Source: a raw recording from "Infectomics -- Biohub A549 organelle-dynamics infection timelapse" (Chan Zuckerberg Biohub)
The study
Live A549 human lung adenocarcinoma cells carrying a fluorescent organelle reporter and a viral-infection sensor are imaged in 3D over time by label-free and light-sheet fluorescence microscopy, uninfected or infected with Zika or dengue virus.

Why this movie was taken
It is one of many fields collected to record organelle dynamics during infection; it was not chosen for what it shows. Condition: dengue virus, MOI 5. Top: fluorescence, green = TOMM20 (mitochondria), magenta = mCherry infection sensor. From general knowledge, not the record, such sensors are anchored in the endoplasmic reticulum and move into the nucleus once the viral protease cuts them. Bottom: label-free phase of the same field, one plane. 0.168 µm per pixel; 32 frames, 24.9 min apart, 5 to 17.88 h after infection (taking the archive's 'hours post perturbation' as the first frame). Frames 7-8 are empty and black; one empty frame was cut from the end. Fluorescence is a projection that may not span the whole cell depth, shown at gamma 0.7 with fixed contrast; the brightest parts can saturate. Bleaching, drift and focus are uncorrected. Uninfected fields (well A4) share the layout; other B4 fields may overlap this one.

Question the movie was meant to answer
Do sensor signal and location, mitochondria, and cell shape or number change over these hours, and in which cells?

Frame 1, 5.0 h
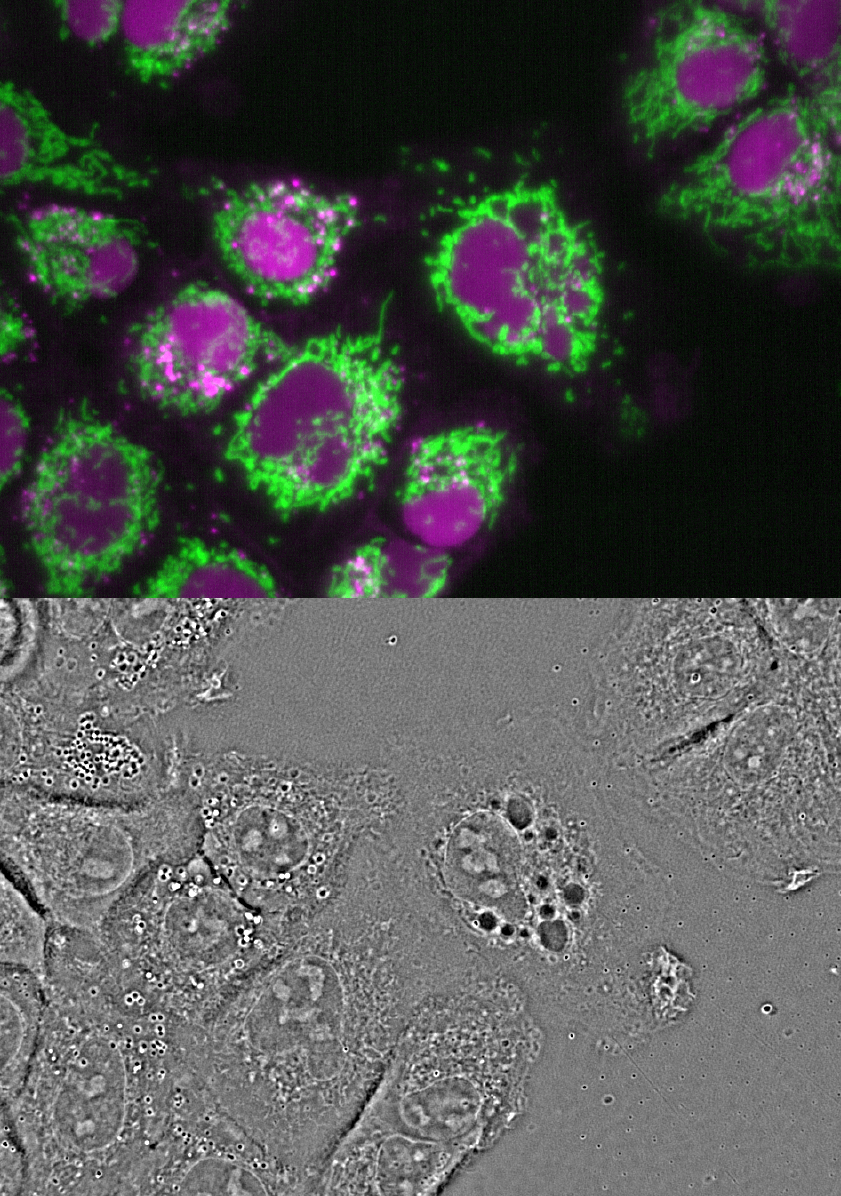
These are A549 lung epithelial cells, spread flat in patches with bare substrate between them. TOMM20, a receptor of the outer-membrane import machinery, marks their mitochondria, which normally keep fusing, dividing and moving along microtubules. Dengue enters by endocytosis, and its RNA is translated at the ER into a polyprotein that the viral NS2B-3 protease helps cut. A sensor of the usual design would be cut too, releasing mCherry from the ER into the nucleus. In other work, dengue proteins also remodel the ER, and the protease cuts mitofusins and so weakens mitochondrial fusion [PMC4696832].

At 5 h the cells look intact: they are spread, with clear nuclear outlines and nucleoli, and their mitochondria form dense perinuclear networks of threads and short rods. Yet mCherry already fills essentially every nucleus, at differing levels, several times above the faint signal left in the cytoplasm of most cells. In uninfected cells of the same dataset it does the opposite, filling a reticular cytoplasm around darker nuclei. The sensor has therefore probably been cut in most of these cells, as MOI 5 would allow, although an ER-anchored reporter in another cell line began to move only about 8 h after infection [PMC9640912], and no image shows this well before virus. Several cells also hold bright mCherry puncta among the mitochondria, probably lysosomes, where mCherry resists degradation; uninfected cells have them too. One large cell at the patch edge contains big vacuoles, with mitochondria threaded between them; vacuolated cells also occur without virus, so infection need not be the cause.

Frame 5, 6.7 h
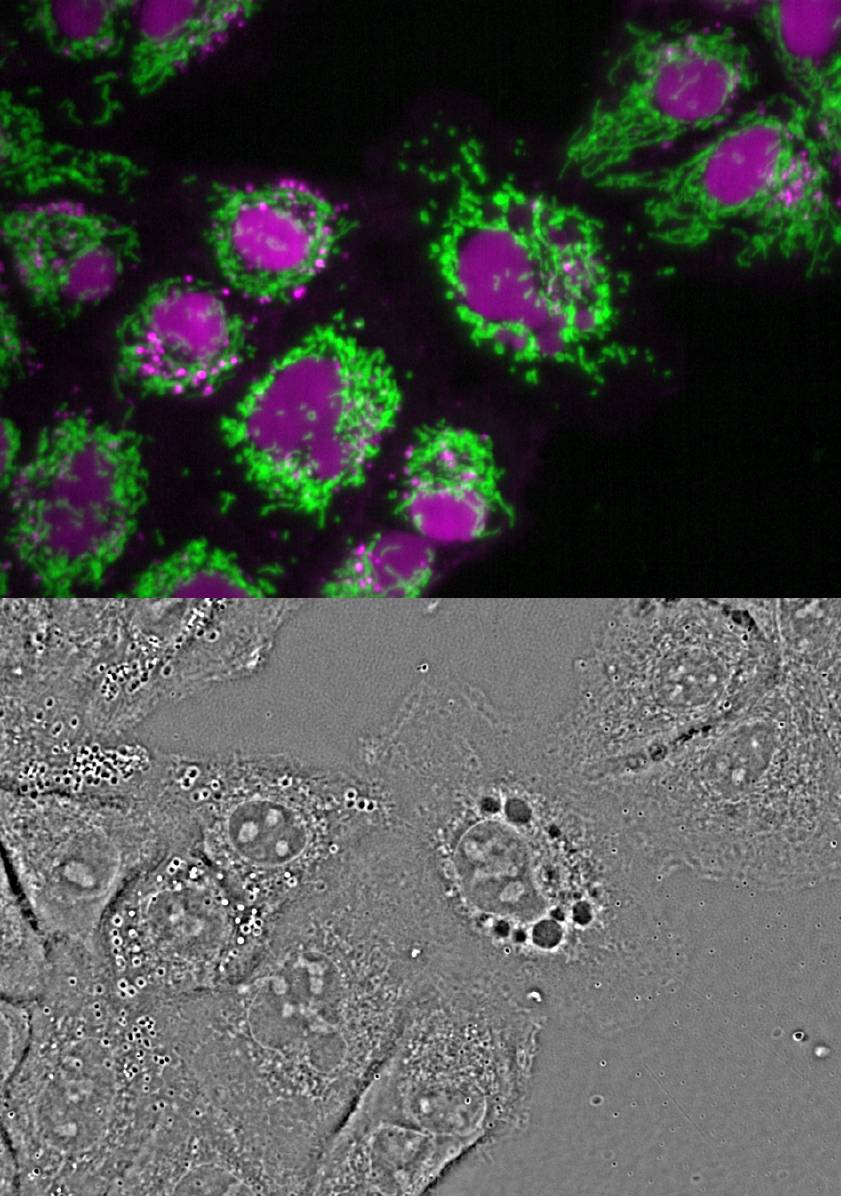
The cells are still shifting the sensor out of the cytoplasm, although none visibly divides or dies. Diffuse cytoplasmic mCherry falls by roughly 40% between 5.0 and 6.7 h, while uninfected fields stay level over the same hours. Nuclei gain unevenly: most change little, the large central one by about a third, and a cell at the field edge behind the pair across the gap nearly doubles as its cytoplasm dims. This pairing fits cutting and nuclear import that are almost complete in most cells and later in the edge cell. Turnover of uncut sensor, or a focus change since the blurred first frame, could add to the cytoplasmic loss.

The vacuolated cell is motile: its ruffles come and go, and by 6.7 h a thin lamella reaches into the gap above it, holding scattered short mitochondria probably carried out along microtubules. In the two cells facing it across the gap, mitochondria remain long threads, now drawn toward the cell edge. The large central cell's mitochondria look somewhat shorter, but fission cannot be separated from a changed focus.

The vacuoles shift around the nucleus but persist. Some coincide with mitochondria-free patches of mCherry, so they may contain reporter or lie over it; simple fluid-filled vacuoles are no longer the safest reading.

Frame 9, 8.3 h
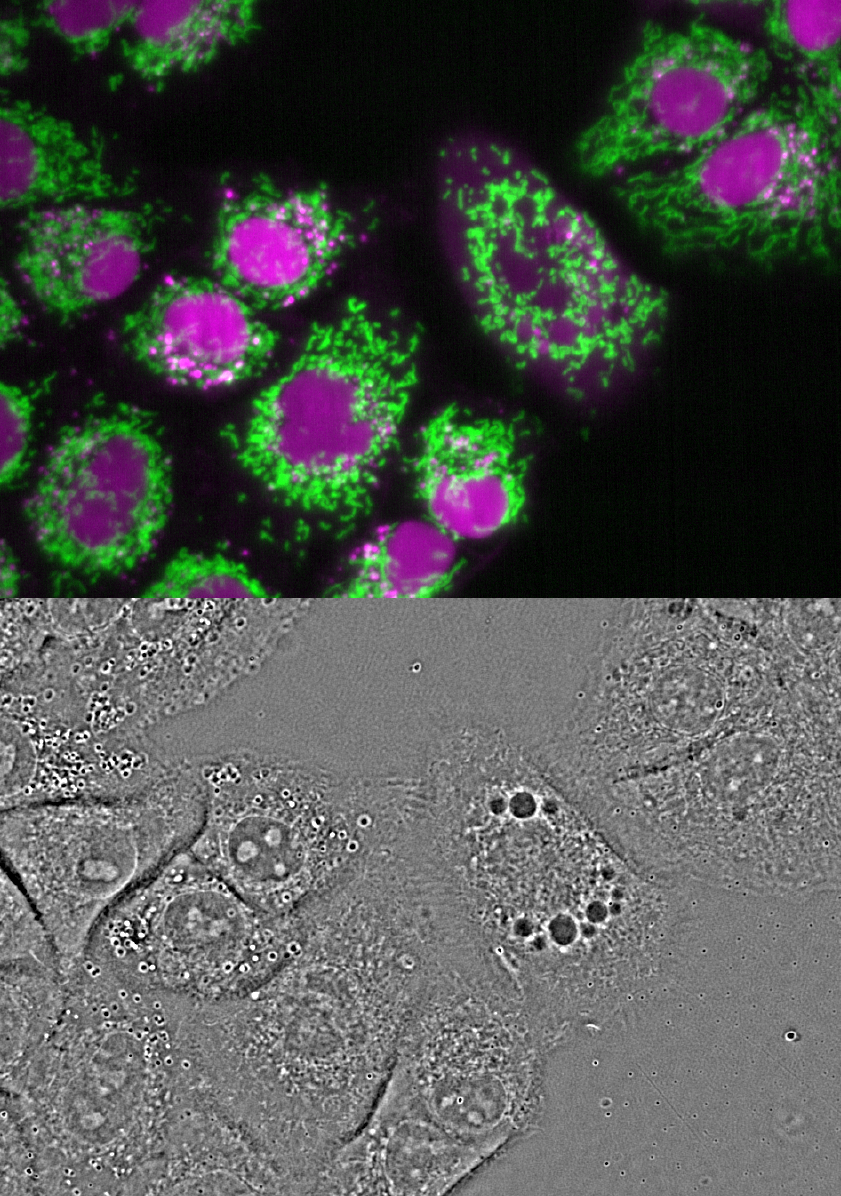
The vacuolated cell has lost the barrier between nucleus and cytoplasm, most likely because its nuclear envelope broke down on entering mitosis. At 7.1 h its nucleus still held mCherry and showed an outline and nucleoli; by 8.3 h the reporter fills the whole cell at a low level, and outline and nucleoli are gone. So at least much of this nuclear mCherry was soluble, kept in by nuclear import, and its loss here reports mixing, not less protease activity. Nuclear rupture is an alternative. The cell is not rounded and no condensed chromosomes can be made out, so division is unproven.

Its mitochondria are now separate short rods spread through the cytoplasm. In other cells, mitotic CDK1 activates Drp1 fission, which would fit, but they were already rather short. The vacuoles persist.

Every tracked interphase nucleus reads about 15-40% brighter than at 7.1 h, so the brightening of the two puncta-rich neighbours is not special to them and gives no evidence of fresh sensor cutting there; focus or illumination probably moved them all together. The edge cell behind the gap pair stands apart only over the longer run, now about 2.6 times its 5 h level.

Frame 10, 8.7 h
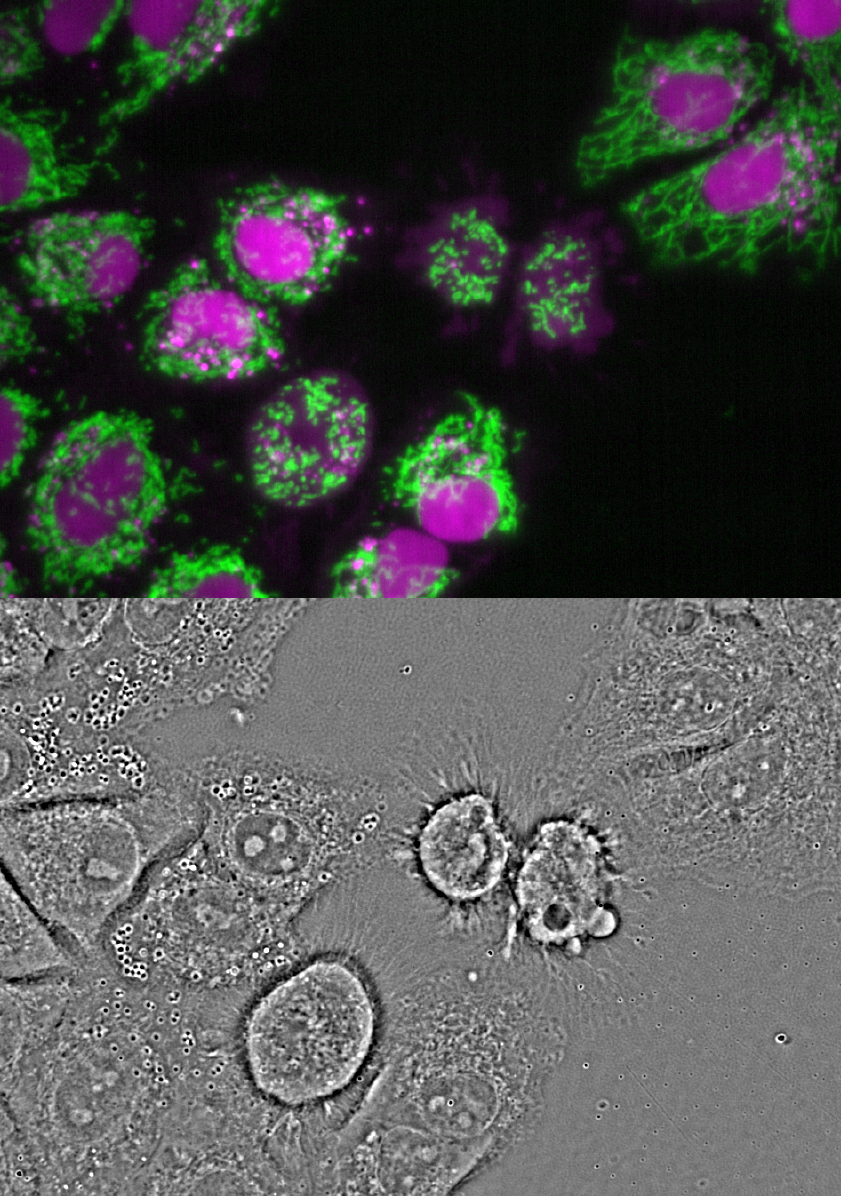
The vacuolated cell has divided, confirming that its earlier mixing of nucleus and cytoplasm was mitotic envelope breakdown rather than rupture. Within 25 minutes it became two rounded cells with retraction fibres and blebs at their edges, as actomyosin cortices contract during and just after cytokinesis. Both daughters inherited short, separate mitochondria. Their mCherry is still diffuse, so neither has yet visibly rebuilt an importing nucleus. At least one large vacuole passed to the blebbing daughter.

The large central cell is now following: it has rounded up, and mCherry that filled its nucleus at 8.3 h has spread through the cell. Its mitochondria are short pieces around a cleared centre, probably where spindle and chromosomes lie. The two interphase cells across the gap keep long threads, so this fragmentation tracks the cell cycle, with no need to invoke dengue.

Both cells carried nuclear reporter before mitosis, unlike uninfected cells, so they were probably infected, and early infection has not stopped them dividing. The puncta-rich neighbours keep bright nuclei, without a clear further rise.

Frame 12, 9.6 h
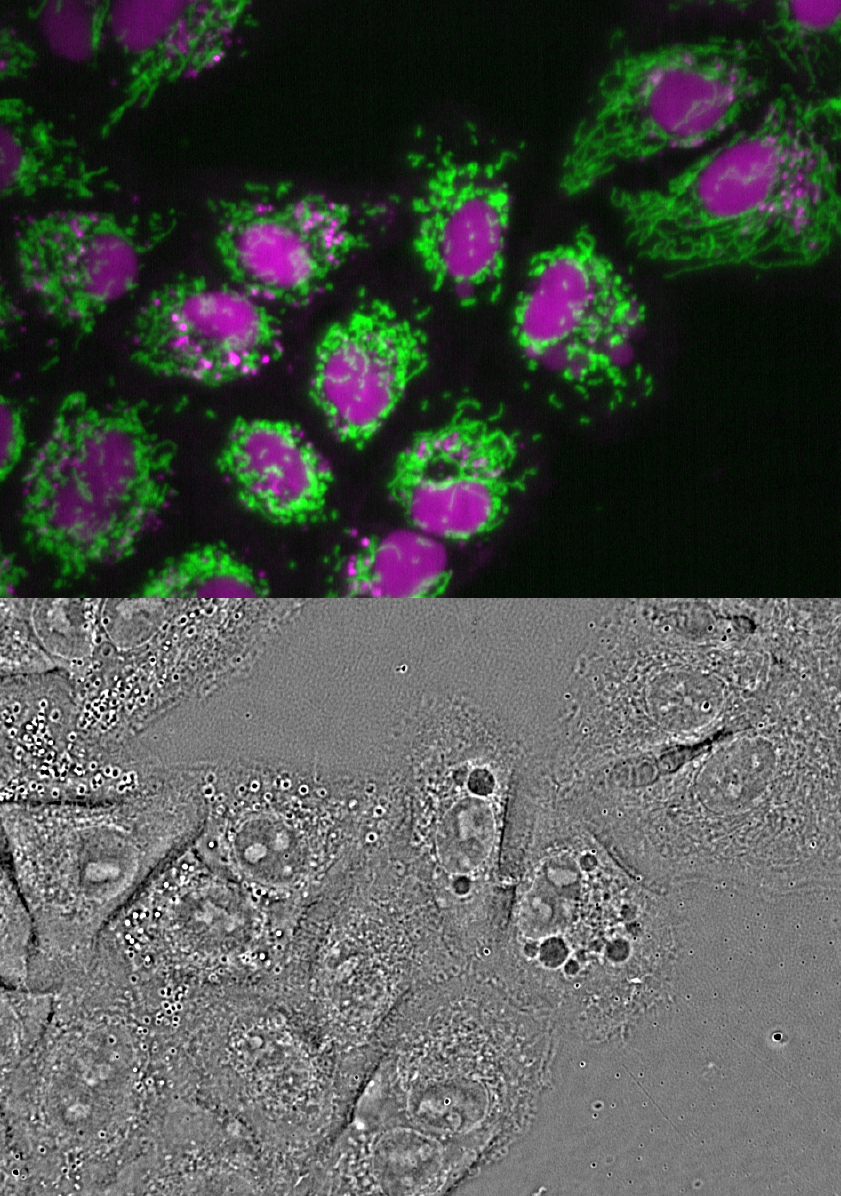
Both divisions have finished, and all four daughters are back in interphase. By 9.2 h the central cell had split in two, while the vacuolated cell's daughters had flattened and already held mCherry in their nuclei. They had thus resealed their envelopes and resumed import within 25 minutes. The central pair trailed, with small, dim nuclei that were larger and brighter by 9.6 h. This refilling needs only recapture of the reporter released at mitosis, so it is not evidence of new protease cutting.

Mitochondria crowd around the new nuclei, still mostly as short rods in the vacuolated pair; a few longer threads in the central pair suggest that fusion is beginning to rebuild the network.

Both vacuolated daughters inherited vacuoles, unevenly. Several coincide with mCherry patches brighter than the surrounding cytoplasm, strengthening the case that some contain reporter.

Interphase nuclei across the field, puncta-rich ones included, have dimmed together as the image sharpens, as expected if the 8.3 h brightening came from focus or illumination.

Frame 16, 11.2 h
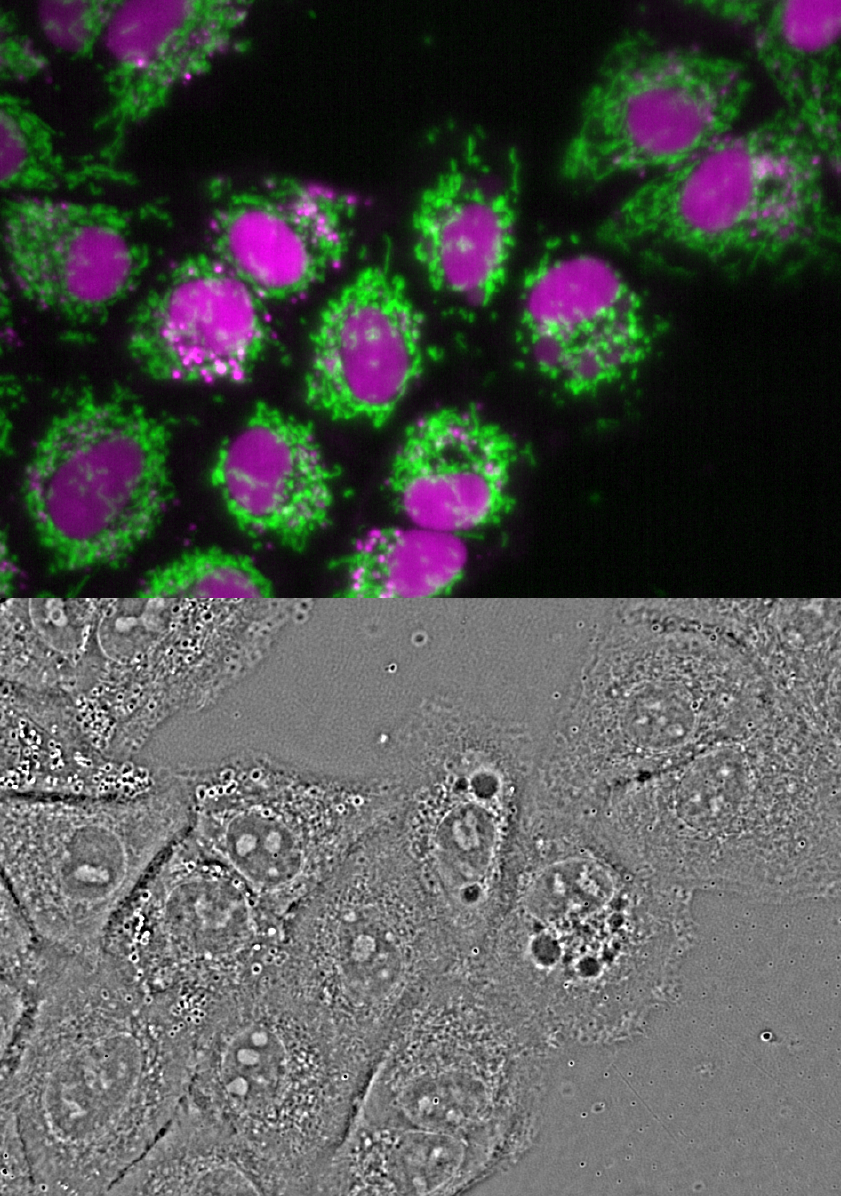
The central cell's daughters are rebuilding interphase nuclei: their nuclear interiors, still grainy at 9.6 h, resolve into a few large, round nucleoli by 11.2 h. After mitosis in other cells, resumed rRNA synthesis and fusion of small nucleoli produce this pattern, so it probably marks normal G1 progress. Their mitochondria are recovering more slowly. In the sharp 10.8 h frame several long threads cross the nucleus of one daughter, so fusion is probably extending the network, while short rods remain around it; the 11.2 h frame is too blurred to show whether those threads persist.

The vacuolated daughter beside the gap gathers its vacuoles and mitochondria next to its nucleus while spreading a broad, mitochondria-poor lamella. Some vacuoles still coincide with mCherry.

Nuclear mCherry rises over the last two frames in every tracked interphase nucleus, by about 20-50%, and the large cell below the puncta-rich pair, though still the dimmest, rises as much as they do. The change therefore follows the softer focus and is not a sign of sensor cutting in particular cells. No cell divides or dies.

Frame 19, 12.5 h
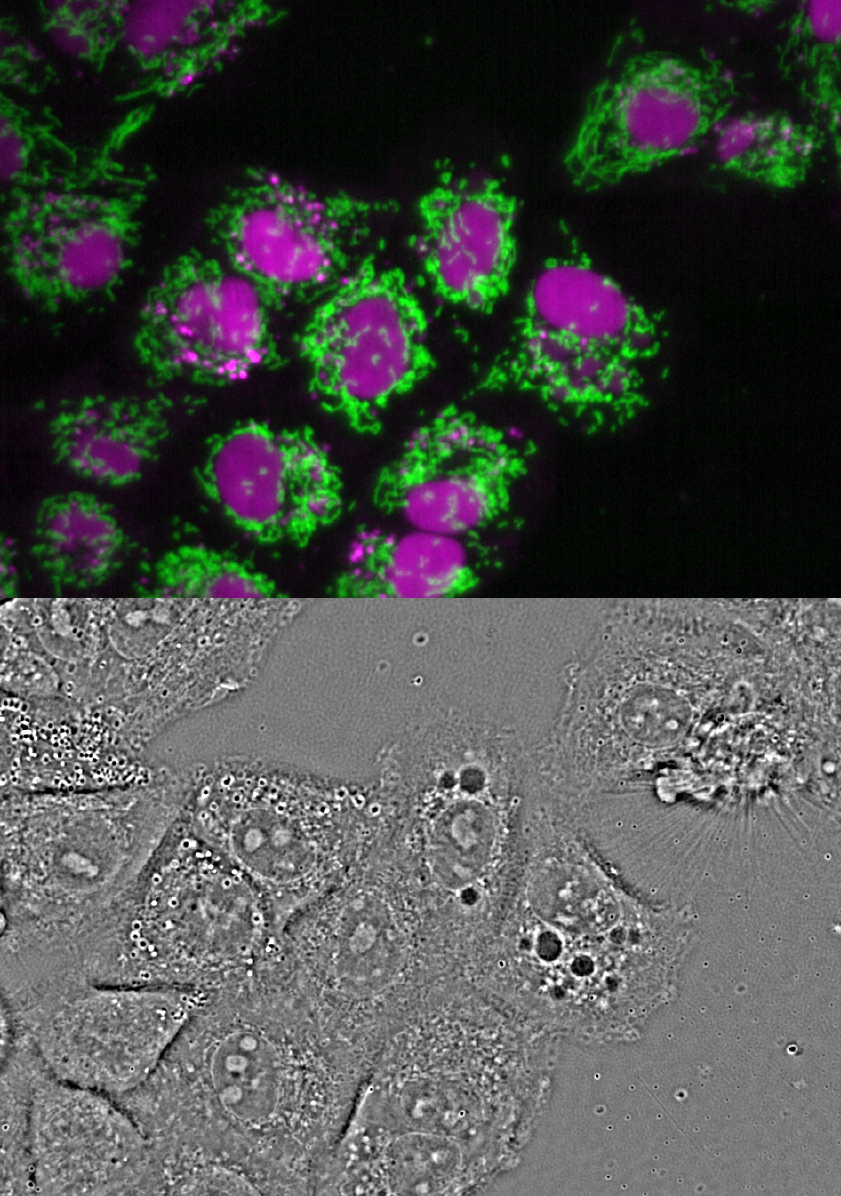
One cell has divided and another is probably dying. The large, dim cell below the puncta-rich pair was approaching mitosis: by 11.6 h its mCherry had left the nucleus, by 12.1 h it had rounded, and by 12.5 h two flattened daughters hold dim nuclei already importing reporter.

The lower cell across the gap behaves differently. At 12.1 h it was still spread, with thread-like mitochondria; 25 minutes later it has collapsed into a rough, blebbed mass trailing retraction fibres, its mitochondria crowded together. Its mCherry stays in a shrunken nucleus, unlike the mixing seen in the mitotic cells. Apoptotic contraction and nuclear condensation fit best, though later frames must confirm it. Its nucleus had long held reporter, so it was probably infected, but no mCherry surge preceded the collapse and dengue cannot be assigned as the cause.

Longer, curved mitochondria persist in the central daughters, suggesting fusion is extending the network, although sharper focus helps. The puncta-rich nuclei are dimmer again, along with most other interphase nuclei, so the 11.2 h brightening was not sensor cutting.

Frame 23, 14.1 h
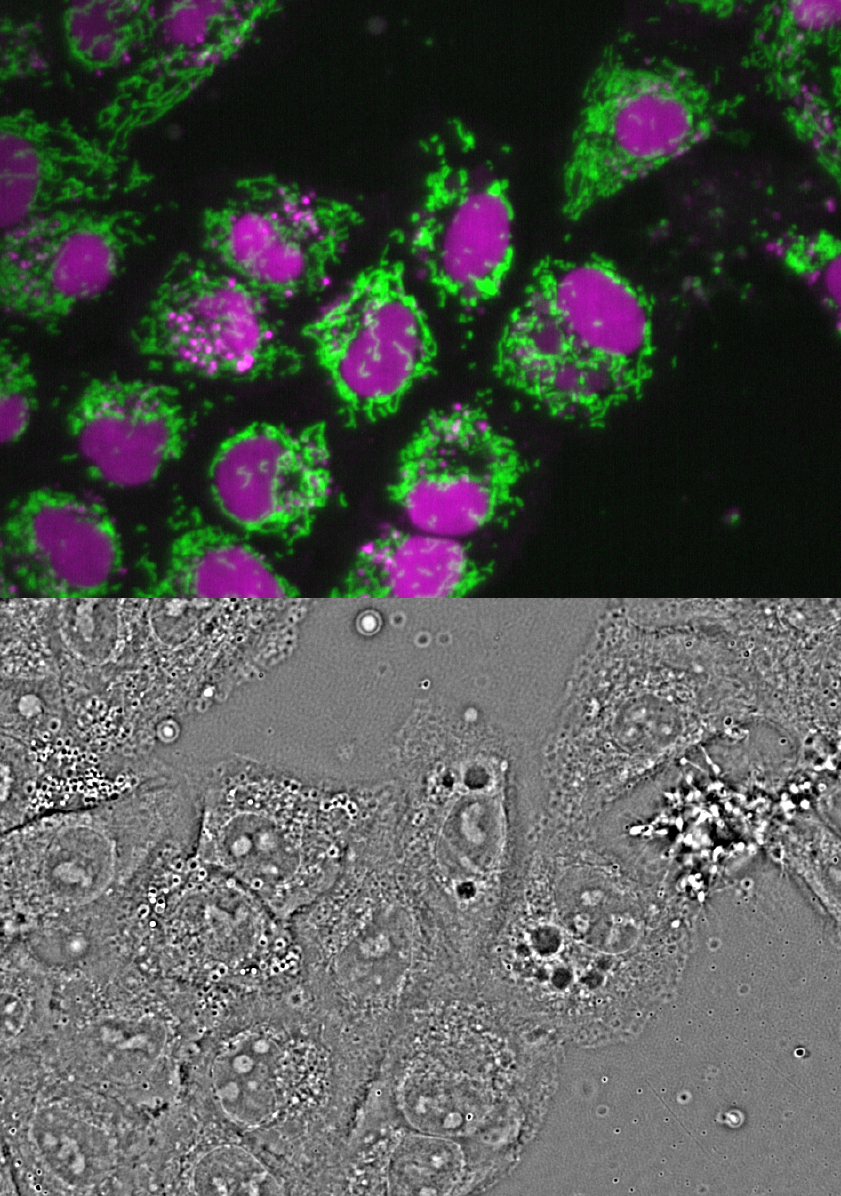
The collapsed cell below the thread-rich cell across the gap has died, confirming the earlier suspicion. By 12.9 h it was a tight ball of blebs; at 13.7 h one smooth lobe still held a compact ball of mCherry, probably condensed nuclear material; and by 14.1 h it had broken into a loose cluster of small bodies, as in apoptosis. Its nuclear mCherry and organized TOMM20 network are gone, leaving only faint scattered signal, although the lifted remains may lie partly outside the projection. The trigger is unknown; its intact neighbour keeps long mitochondria, so death is not visibly spreading.

The latest daughters progress through early interphase: their nuclei enlarge, refill with mCherry and regain nucleoli. Their mitochondria remain mostly short, whereas the older central daughters keep long, curved and partly joined threads through several frames. Fusion therefore probably is rebuilding their networks, a recovery that outlasts nuclear reassembly by hours.

The vacuoles persist, and mitochondria lengthen around those in the larger vacuolated daughter. The thread-rich cell, which has not divided, now holds about a third more nuclear mCherry than in comparably sharp frames at 10.4-11.6 h. Slow accumulation of cut reporter would fit, though the cell also changed shape when its neighbour collapsed. The puncta-rich nuclei show no such lasting gain.

